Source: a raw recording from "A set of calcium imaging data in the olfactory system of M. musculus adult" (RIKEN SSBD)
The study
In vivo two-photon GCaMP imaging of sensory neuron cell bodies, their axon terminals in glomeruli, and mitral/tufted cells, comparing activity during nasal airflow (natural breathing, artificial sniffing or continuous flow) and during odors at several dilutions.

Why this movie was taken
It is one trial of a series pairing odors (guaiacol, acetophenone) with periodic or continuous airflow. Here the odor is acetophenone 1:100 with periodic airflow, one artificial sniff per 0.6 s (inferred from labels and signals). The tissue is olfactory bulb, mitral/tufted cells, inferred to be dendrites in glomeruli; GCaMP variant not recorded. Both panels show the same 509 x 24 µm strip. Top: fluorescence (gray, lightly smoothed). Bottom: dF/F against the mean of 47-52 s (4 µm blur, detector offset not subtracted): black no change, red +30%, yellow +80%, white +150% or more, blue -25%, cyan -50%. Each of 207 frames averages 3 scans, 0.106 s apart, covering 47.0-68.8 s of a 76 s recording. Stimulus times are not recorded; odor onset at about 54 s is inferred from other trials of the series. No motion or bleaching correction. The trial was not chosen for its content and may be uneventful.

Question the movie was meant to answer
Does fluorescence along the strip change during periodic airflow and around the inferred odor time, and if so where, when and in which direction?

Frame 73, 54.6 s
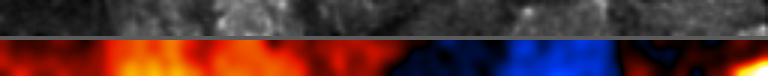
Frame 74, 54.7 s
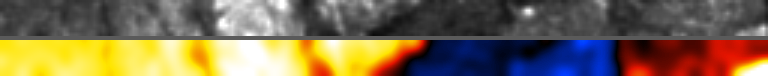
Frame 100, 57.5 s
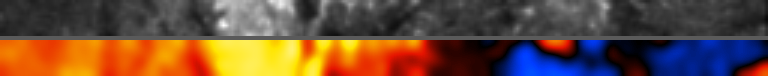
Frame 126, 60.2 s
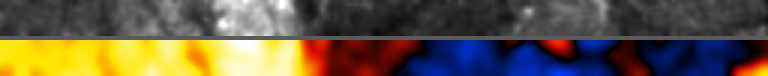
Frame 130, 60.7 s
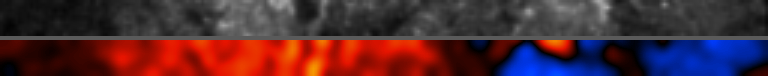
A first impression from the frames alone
Neighbouring glomeruli driven to similar dF/F by acetophenone have opposite aftermaths. Seen: all three areas reach about 140-150% early in the odor. Afterwards the second patch sinks 35-39% below its mean and almost loses the sniff rhythm. The far neuropil is only slightly low and regains small peaks. The dim neuropil follows each sniff with peaks of 12-22%, up from 5-12% before the odor. A sharp border separates the enhanced and silenced tissue from about 62.6 s. Drive alone therefore does not predict the after-effect. Inference: depression and potentiation of airflow responses may be specific to the receptor type or glomerulus. Simple release from inhibition by the silenced neighbour is weakened, because the dim neuropil stays enhanced at 66-68 s while that neighbour's rhythm returns. Caveats: the uncorrected offset compresses dF/F in dim tissue, and clipping hides the true peaks.

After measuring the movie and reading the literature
After an odor, neighbouring glomeruli react oppositely to air
In both acetophenone trials examined in one strip of mouse smell centre, two patches nearly stopped responding to puffs of plain air after the odor while a patch between them responded about 30-50% more strongly, for reasons not yet tested.

Not tested here: whether the effect starts in the receptor axons, and whether leftover odor causes it. No blank, axon or same-odor dilution trial was available.

Each artificial sniff makes most of this strip flicker at about 1.67 Hz. Acetophenone excites the left part for about six seconds. Afterwards, in 2 of 2 periodic acetophenone trials, the second bright patch drops by a third or more and loses most of its sniff response (0.06-0.23 of normal), while the dim area beside it responds 1.25-1.5 times as strongly as before. The increase builds up from normal or below over several seconds.

Two parts of the first report need correcting. The far area is silenced too (0.27-0.50); detector offset hid this. And equal drive cannot be read from a colour scale that clips at 150%. Comparing each peak with the area's own earlier sniff response avoids the offset: far and dim are then similar (8.6 and 9.3; repeat 10.5 and 8.9), the second patch is not (4.9 and 4.8). So one comparable pair diverges, in both trials.

Across seven areas, peak drive did not rank with aftermath in any of four trials. This is weak evidence, and under guaiacol mean drive tended to go with more depression. Yet the rightmost patch is silenced after a brief excitation, and the fourth area stays near normal after a strong one. The after-effect seems to depend on glomerulus and odor, from one strip, inferred to be one animal.

In 2 of 2 guaiacol trials the second patch and far area are again depressed, but the dim area is not enhanced (0.93, 0.85). Silent neighbours are thus not sufficient, though drive, dilution and other inhibition also differ. A different weak area is enhanced after guaiacol (1.54, 1.78), so enhancement is neither unique to the dim area nor tied to strong excitation.

Leftover odor is the strongest rival. A slow climb argues against it; a small tonic rise in one continuous-flow trial (3-5%) argues for it, and phase cannot decide. Averaging three scans affects before and after alike; the excerpt hides earlier history. Focus, airflow strength and leak are unlikely.

PMC13066794 already describes inverted after-activity of mitral/tufted glomeruli, and PMC4585128 habituation independent of response size. What remains new, from limited searching, is an odor-excited glomerulus with enhanced airflow response. The probable source, Iwata et al. 2017, could not be read.

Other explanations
1. Leftover acetophenone exciting a sensitive glomerulus on each sniff (0.35). For: means +5 to +9%; G2 decays slowly; one continuous-flow trial stays +3 to +5% (the other about +2%), within 1-2 frame SDs of 2.5%. Against: dim starts at or below normal and climbs for several seconds. Recovery from adaptation under residual odor could do the same. The phase test is uninformative, since odor and airflow phases in dim differ by only 2-5 degrees.

2. Release from inhibition (0.15). Against G2 as the source: in guaiacol G2 is also silenced (0.19x early in both; -37/-38%), far and G7 too, without dim enhancement in 2 of 2; no gradient towards G2. For: G6 is depressed only in guaiacol, so total inhibition differs, and drive of dim differs too.

3. Offset, clipping, averaging or excerpting (0.03 for the divergence). These produced the 'similar dF/F' and 'slightly low far' readings. Three-scan averaging damps sniff amplitude equally before and after. Sampling is about 5.7 frames per cycle. Excerpting from 47 s hides earlier history and the end of recovery.

4. Stronger airflow after odor (0.03): G6 is 0.89-1.05x, far and G7 fall.

5. Focus change, motion or light leak (0.04): structure stable; dim and G2 in phase (r=0.91), so lost leak would shrink dim.

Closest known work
Nearest: PMC13066794 (opened). Mouse mitral/tufted glomeruli show ON and OFF vectors that are anticorrelated (median 123.8 deg) and persist. Same: odor-driven glomeruli depressed for seconds afterwards. Differs: population vectors of activity; in passages read, no airflow-locked gain and no odor-excited glomerulus with enhanced after-response. That last item is what is left as new.

PMC4585128 (opened): 30 s odor depresses later odor responses uniformly whatever the initial intensity, attributed to receptor neurons. Same: depression does not scale with response size. Differs: test odors after a minute or more, no opposite outcomes in passages read.

PMC8474650 (opened): heterogeneous adaptation of mitral/tufted output. Differs: repeated odor pulses.

PMC13116878 (opened): glomerulus-specific basal activity partly driven by airflow. Differs: no seconds-scale aftermath in passages read.

PMC7378796 (opened): respiration-locking; no aftermath in passages read. PMC4219419 (opened): no match for offset terms.

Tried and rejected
Clipped dF/F as drive: replaced by linearised gray and offset-free ratios. Near-full offset subtraction as a point estimate: unstable, bound only. Continuous-flow sniff ratios: no rhythm outside odor, noise. G2 light leak: wrong sign. Phase test of residual odor: cannot discriminate. Cross-correlation shift over tissue of changing brightness: implausible, not used. Single-harmonic amplitude disagrees modestly with per-cycle medians for dim (1.28x and 1.34x per cycle against 1.41x and 1.32x fitted over the whole post period). A check was empty. A search on facilitation was refused for lack of budget, so the novelty check is thin.

